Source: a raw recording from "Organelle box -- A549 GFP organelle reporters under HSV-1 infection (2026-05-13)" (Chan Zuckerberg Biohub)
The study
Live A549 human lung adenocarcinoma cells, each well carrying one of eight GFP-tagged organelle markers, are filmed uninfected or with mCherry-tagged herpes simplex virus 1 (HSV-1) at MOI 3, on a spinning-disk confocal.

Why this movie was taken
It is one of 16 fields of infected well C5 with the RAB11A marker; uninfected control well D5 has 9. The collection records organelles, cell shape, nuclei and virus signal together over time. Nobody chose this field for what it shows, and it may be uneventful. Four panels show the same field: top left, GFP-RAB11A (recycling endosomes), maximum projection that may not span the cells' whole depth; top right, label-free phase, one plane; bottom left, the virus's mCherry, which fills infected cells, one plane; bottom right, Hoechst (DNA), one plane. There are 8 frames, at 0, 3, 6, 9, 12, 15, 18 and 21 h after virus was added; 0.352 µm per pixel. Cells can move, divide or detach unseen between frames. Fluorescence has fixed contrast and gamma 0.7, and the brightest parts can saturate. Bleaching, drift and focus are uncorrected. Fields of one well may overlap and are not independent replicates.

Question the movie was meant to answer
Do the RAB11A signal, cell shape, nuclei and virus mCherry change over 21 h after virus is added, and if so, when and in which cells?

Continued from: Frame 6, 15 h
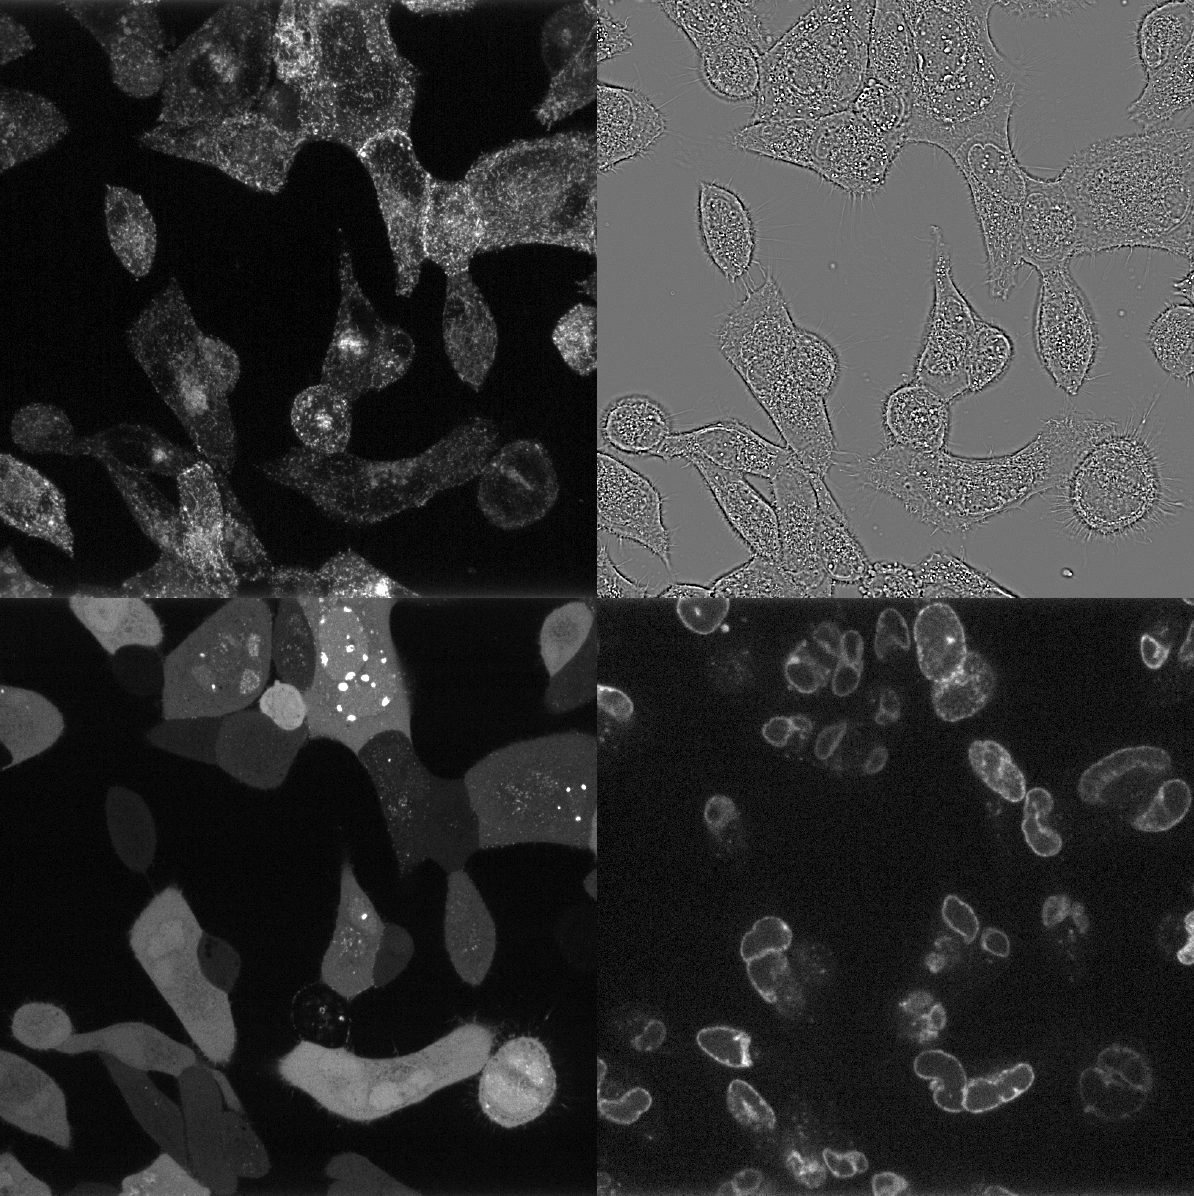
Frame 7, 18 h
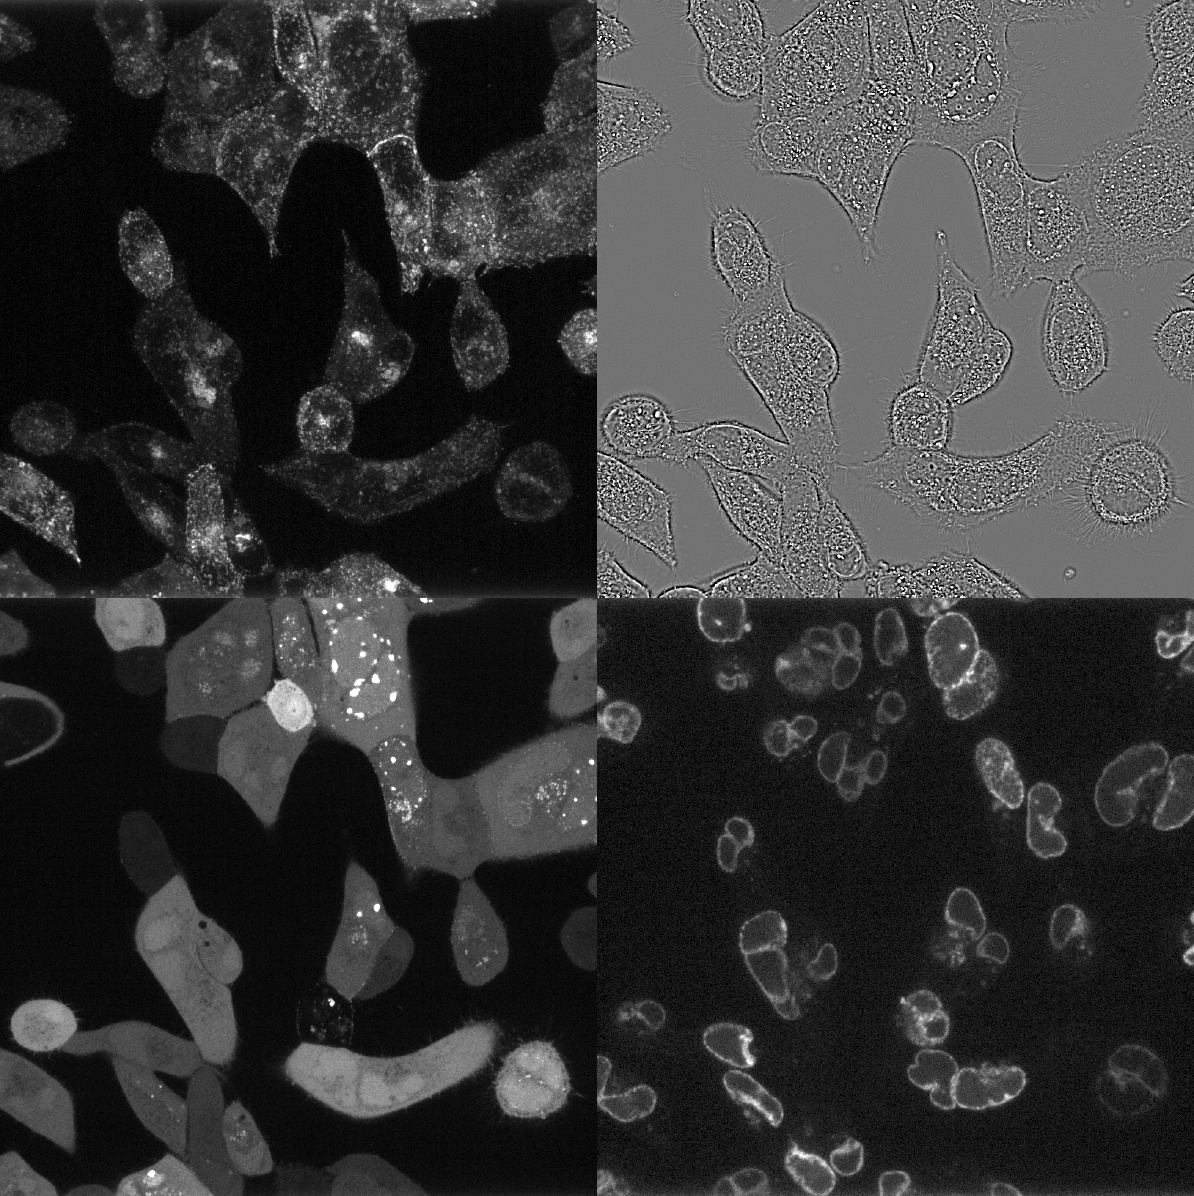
Late infection now intensifies cell by cell, and neighbours may be fusing. The small, dim cell beside the central-left cell has risen about sixfold and now nearly matches its mCherry level. Fusion and cytoplasmic mixing would explain this, but a partial boundary remains and rapid expression of its own is possible. The isolated left cell has moved to touch the same bright cell yet stays dim, so contact alone does not equalise them. The two bridging cells, unequal at 15 h, now have the same level, with RAB11A still lining the contact between them.

Viral protein probably accumulates in the left bridging cell, where bright mCherry foci appear in and beside the nucleus. The binucleate cell stays round, with mCherry puncta lining the cleft where RAB11A formed a bar; virus gathering on those membranes is only a guess.

The left-edge cell shows mCherry only as a sharp rim around a dark interior, where phase and RAB11A show an intact cell body. A small dark notch had already cut into it at 15 h, so a dim neighbour pressing into or over it is likelier than membrane leakage.

RAB11A clusters stay dense beside nuclei in the central cell and brighten in the central-left cell, suggesting compaction rather than loss of recycling membranes.

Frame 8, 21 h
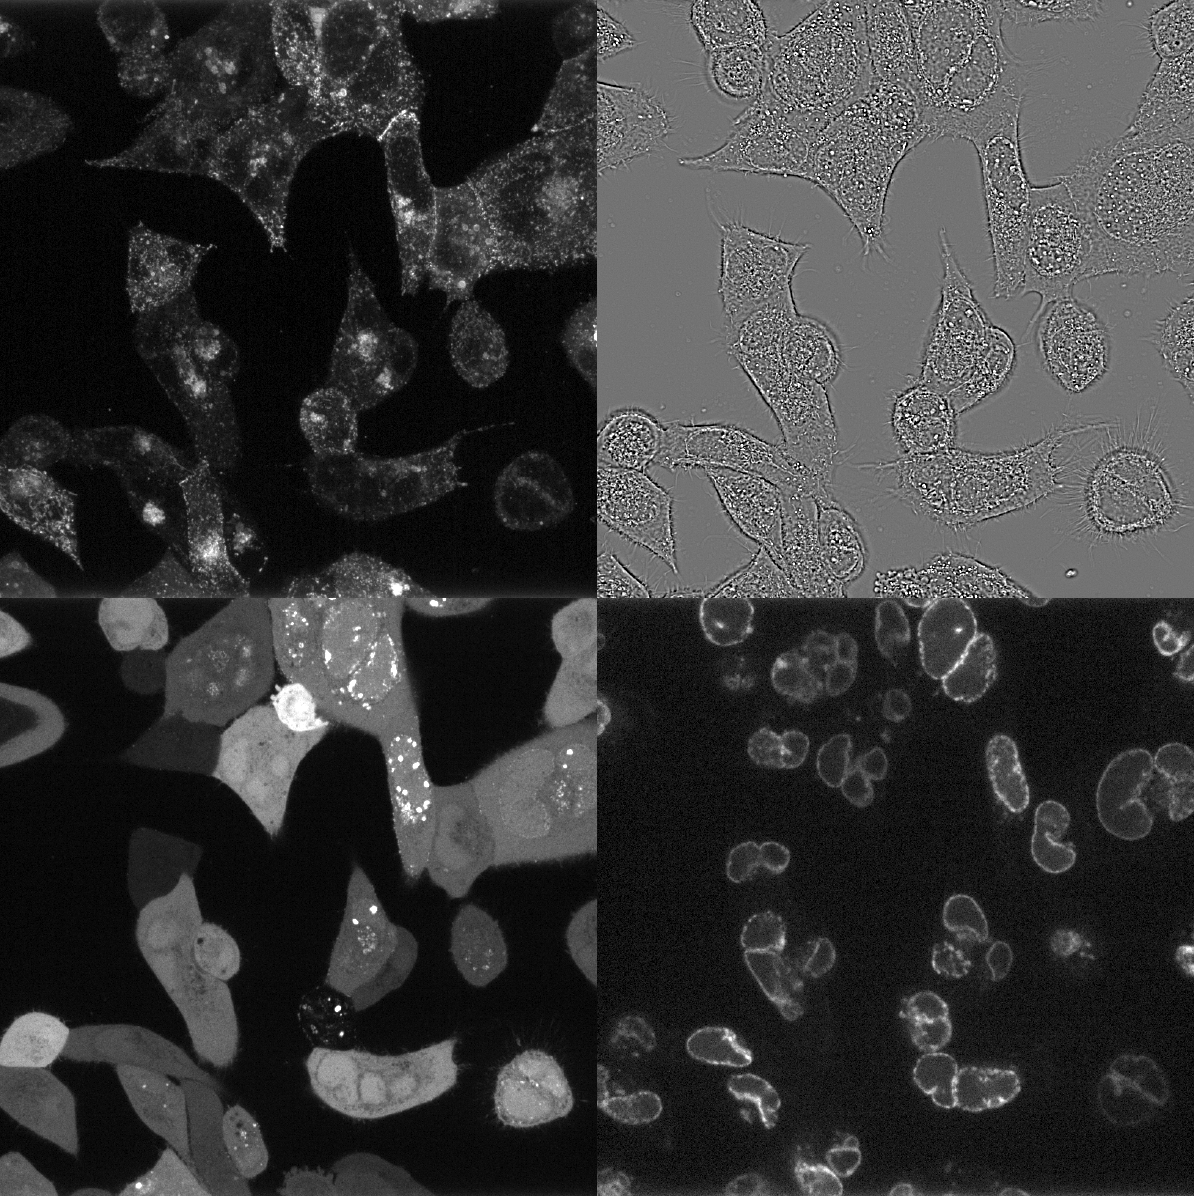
Infection keeps advancing cell by cell without widespread lysis, and the case for fusion now differs between neighbours. At the top, the dark slit beside the large cell has gone and the narrow speckled cell's cytoplasm runs into it at the same mCherry level. Both bridging cells and the large cell at right have converged on that level too, from a roughly tenfold spread at 15 h. This suggests cytoplasmic mixing along the chain, but RAB11A-rich borders still separate the left bridging cell from its neighbours, so complete fusion there is doubtful and independent expression remains possible. The small companion of the central-left cell, by contrast, is rounder, sharply bounded and about 1.5 times brighter, weakening my earlier fusion reading.

Large foci in the left bridging nucleus multiply, while those in the top cell now line its nuclear edges, perhaps as viral protein redistributes. The multilobed upper cell brightens strongly.

Adhesion fails locally: the elongated positive cell retracts, leaving fibres, and the teardrop cell loses its tether and rounds. The isolated dim cell respreads. The left-edge rim has thickened into an mCherry-filled crescent, making simple leakage less likely still.

RAB11A forms brighter juxtanuclear clusters in several lower-left cells while those in the central cells dim, supporting uneven compaction of recycling membranes rather than general loss.

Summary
RAB11A-marked recycling endosomes return internalised membrane to the cell surface, while HSV-1 replicates in the nucleus and takes its envelope from cytoplasmic membranes; in other work Rab11 is one of the Rabs this envelopment needs (PMC8262985). At 0–3 h, these A549 cells are spread in an incomplete sheet, with scattered RAB11A puncta, juxtanuclear clusters and chromatin-filled nuclei; mCherry is absent at 0 h and barely detectable in one probably binucleate cell at 3 h. By 6 h many cells have contracted, opening gaps, although only that cell is clearly positive. Expression appears in many more cells at 9 h, strengthens at 12 h and reaches most of the field by 15–21 h, at different levels in neighbours. This stagger fits asynchronous progress of the initial infection; secondary spread cannot be excluded. From 9 h, and clearly by 12–15 h, many nuclei become Hoechst rims around dim interiors, probably because replication compartments displace chromatin, as described for HSV-1 (PMC6832731). RAB11A persists and, from 12–15 h in the central cells and by 18–21 h elsewhere, gathers into coarse juxtanuclear clusters. Some cells respread and others round, without widespread visible lysis. Neighbours at the top converge on one mCherry level by 21 h, so fusion is possible, but RAB11A-rich borders remain between some of them.

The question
Largely answered: all four readouts change, but not together, and uninfected fields do not share the changes. Cell cover falls from about 84% at 3 h to 75% at 6 h and 59% at 12 h, then stays near 60% although single cells respread; three uninfected fields instead fill to 97–100% and contain dividing cells. mCherry is clear in one cell at 6 h, in about a third of the cell area at 9 h, half at 12 h and roughly 90% by 18–21 h. Nuclear rims become common at 9–15 h and mark most measured nuclei by 15–21 h, against few in uninfected fields; some faint cells already have them, so reporter level is a loose guide. RAB11A contrast between clusters and the rest of the cell rises by about half by 21 h, unevenly between cells, and also rises in two other infected fields, while in uninfected fields it falls slightly; overall GFP dims in both, so bleaching does not explain the clustering. Virus is therefore the probable cause of all four changes, though these are single wells and fields within a well are not independent. Whether RAB11A clustering follows from infection directly or from cell contraction remains open.

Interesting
1. Most cells contract before their own mCherry is detectable (6 h), then some respread while expressing it (12–21 h). Uninfected fields keep spreading, so an early viral effect on adhesion or actin is favoured over general stress; a well-specific handling effect is not excluded. The sequence is fairly certain, the mechanism is not. Test with UV-inactivated virus, imaged more often.

2. Large mCherry foci form in only some nuclei: in the top cell from 9 to 12 h and in the left bridging nucleus by 18–21 h; those in the top cell later lie along nuclear edges. In the top cell most sit in a nucleus still filled with chromatin. They could be assembly sites or reporter aggregates. The foci are clear, their identity is a guess. Test by staining for capsid and ICP8, with correlative electron microscopy.

3. One rounded central cell keeps bright mCherry puncta with little diffuse signal from 9 to 21 h, beside strongly positive neighbours, and has prominent RAB11A clusters. Its nucleus becomes two Hoechst-rimmed compartments by 18–21 h, which favours an infection of its own over mere uptake of neighbours' particles; a similar punctate cell occurs in another infected field. Confidence is low to moderate. Test with ICP4 and lysosome staining, and by mixing labelled infected with uninfected cells.

